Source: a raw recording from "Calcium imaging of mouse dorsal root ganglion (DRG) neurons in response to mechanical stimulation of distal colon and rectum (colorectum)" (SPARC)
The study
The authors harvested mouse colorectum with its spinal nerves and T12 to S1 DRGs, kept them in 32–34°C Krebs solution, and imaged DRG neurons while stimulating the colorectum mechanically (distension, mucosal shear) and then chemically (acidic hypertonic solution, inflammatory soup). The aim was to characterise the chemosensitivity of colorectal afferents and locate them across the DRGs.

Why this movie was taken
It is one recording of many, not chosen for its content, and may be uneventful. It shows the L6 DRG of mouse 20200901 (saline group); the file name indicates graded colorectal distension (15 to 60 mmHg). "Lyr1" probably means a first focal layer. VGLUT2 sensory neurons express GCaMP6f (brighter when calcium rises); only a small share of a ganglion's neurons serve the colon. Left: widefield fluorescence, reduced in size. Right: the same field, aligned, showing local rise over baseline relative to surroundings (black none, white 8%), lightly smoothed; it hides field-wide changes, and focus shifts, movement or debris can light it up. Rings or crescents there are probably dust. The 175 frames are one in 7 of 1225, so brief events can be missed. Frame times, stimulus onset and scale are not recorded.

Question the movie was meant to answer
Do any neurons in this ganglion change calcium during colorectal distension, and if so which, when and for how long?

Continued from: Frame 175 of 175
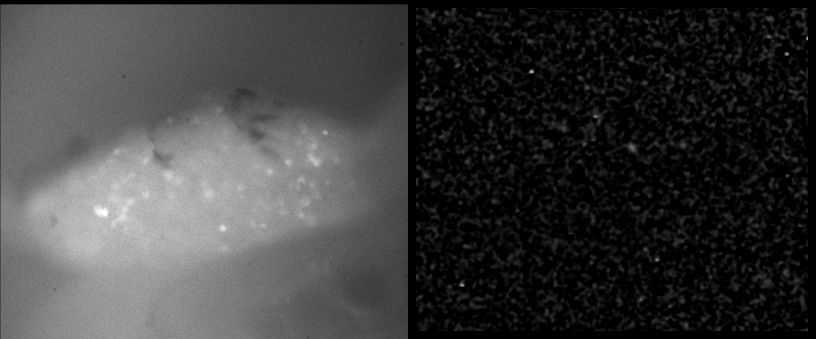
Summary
VGLUT2 sensory neurons in the L6 ganglion link peripheral endings to the spinal cord. Spikes reaching the soma open calcium channels and brighten GCaMP6f, and pumps, exchangers and stores then remove the calcium. Most neurons stayed near rest throughout. One neuron at the upper margin dominated. Its calcium rose from frame 14 to a modest, uneven peak of about 15% near 26 and was still raised at 41. A second rise from frame 43 peaked near 25% at 51 to 53 and fell from about 57 to a low at 72. Weak, irregular activity then restarted abruptly at 73 and ended by about 96. A third rise from 108 reached about 31% by 116, eased from about 124, fell steeply after 132 and was near rest by 155. The map's ceiling hides these peaks and early declines, so the plateaus are not flat: firing probably adapted. Weaker, less certain rises came from a right-cluster soma (frames 4 to about 55, and about 112 to the end), the centre (near 40), left of centre (near 100) and by the fold (late).

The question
The movie answers this partly. At least one neuron changes calcium strongly: the upper-margin cell, in about frames 14 to 41, 43 to 72 and 108 to 155, with weak activity between 73 and 96. Frames 52 and 120 show it near its peaks; frames 1, 105 and 175 show it at rest. The right-cluster soma probably changes too, because its signal outlasts the tissue shifts. The other candidates are too weak or too entangled with movement to count as responders. Whether distension caused any of this cannot be settled. The tissue shifts that accompany the two strong responses each last about 24 sampled frames, roughly 4 to 5 seconds if the recording runs the usual 30 to 35 seconds, close to the 5-second pressure steps described for this preparation (PMC6513768). That fits an adapting afferent under successive steps. Against a simple stimulus lock, in a companion recording of this ganglion the same cell makes one large early rise and does not respond at the start of three later shifts. Without frame times or pressure, neither threshold nor latency can be given, and brief events may be missed.

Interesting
1. The upper-margin neuron's three main responses grow in order, about 15, 25 and 31% above rest, and the third is also the longest. This may be graded coding of pressure by one afferent. Sure of the sizes, unsure of the cause; align traces with pressure and repeat the steps in random order.

2. The ganglion starts to shift about one sampled frame before each strong response, and both responses begin to fall while the tissue is still displaced; the third falls faster once it settles. Distension might tug the nerve while the afferent adapts and is then released, or the tug might excite the axon directly. Movement alone does not create the signal, because similar shifts in the companion recording leave this cell dark. The timing is clear, the cause a guess; pin the nerve, pull it without distension, or block conduction between colon and ganglion with lidocaine.

3. The strong responder is dim at rest, while the brightest somata show no convincing large response. Bright cells may express more sensor, be stressed with high resting calcium, or serve other targets. Low confidence; test with a calcium-insensitive reference label, nerve stimulation and retrograde tracing from the colon.

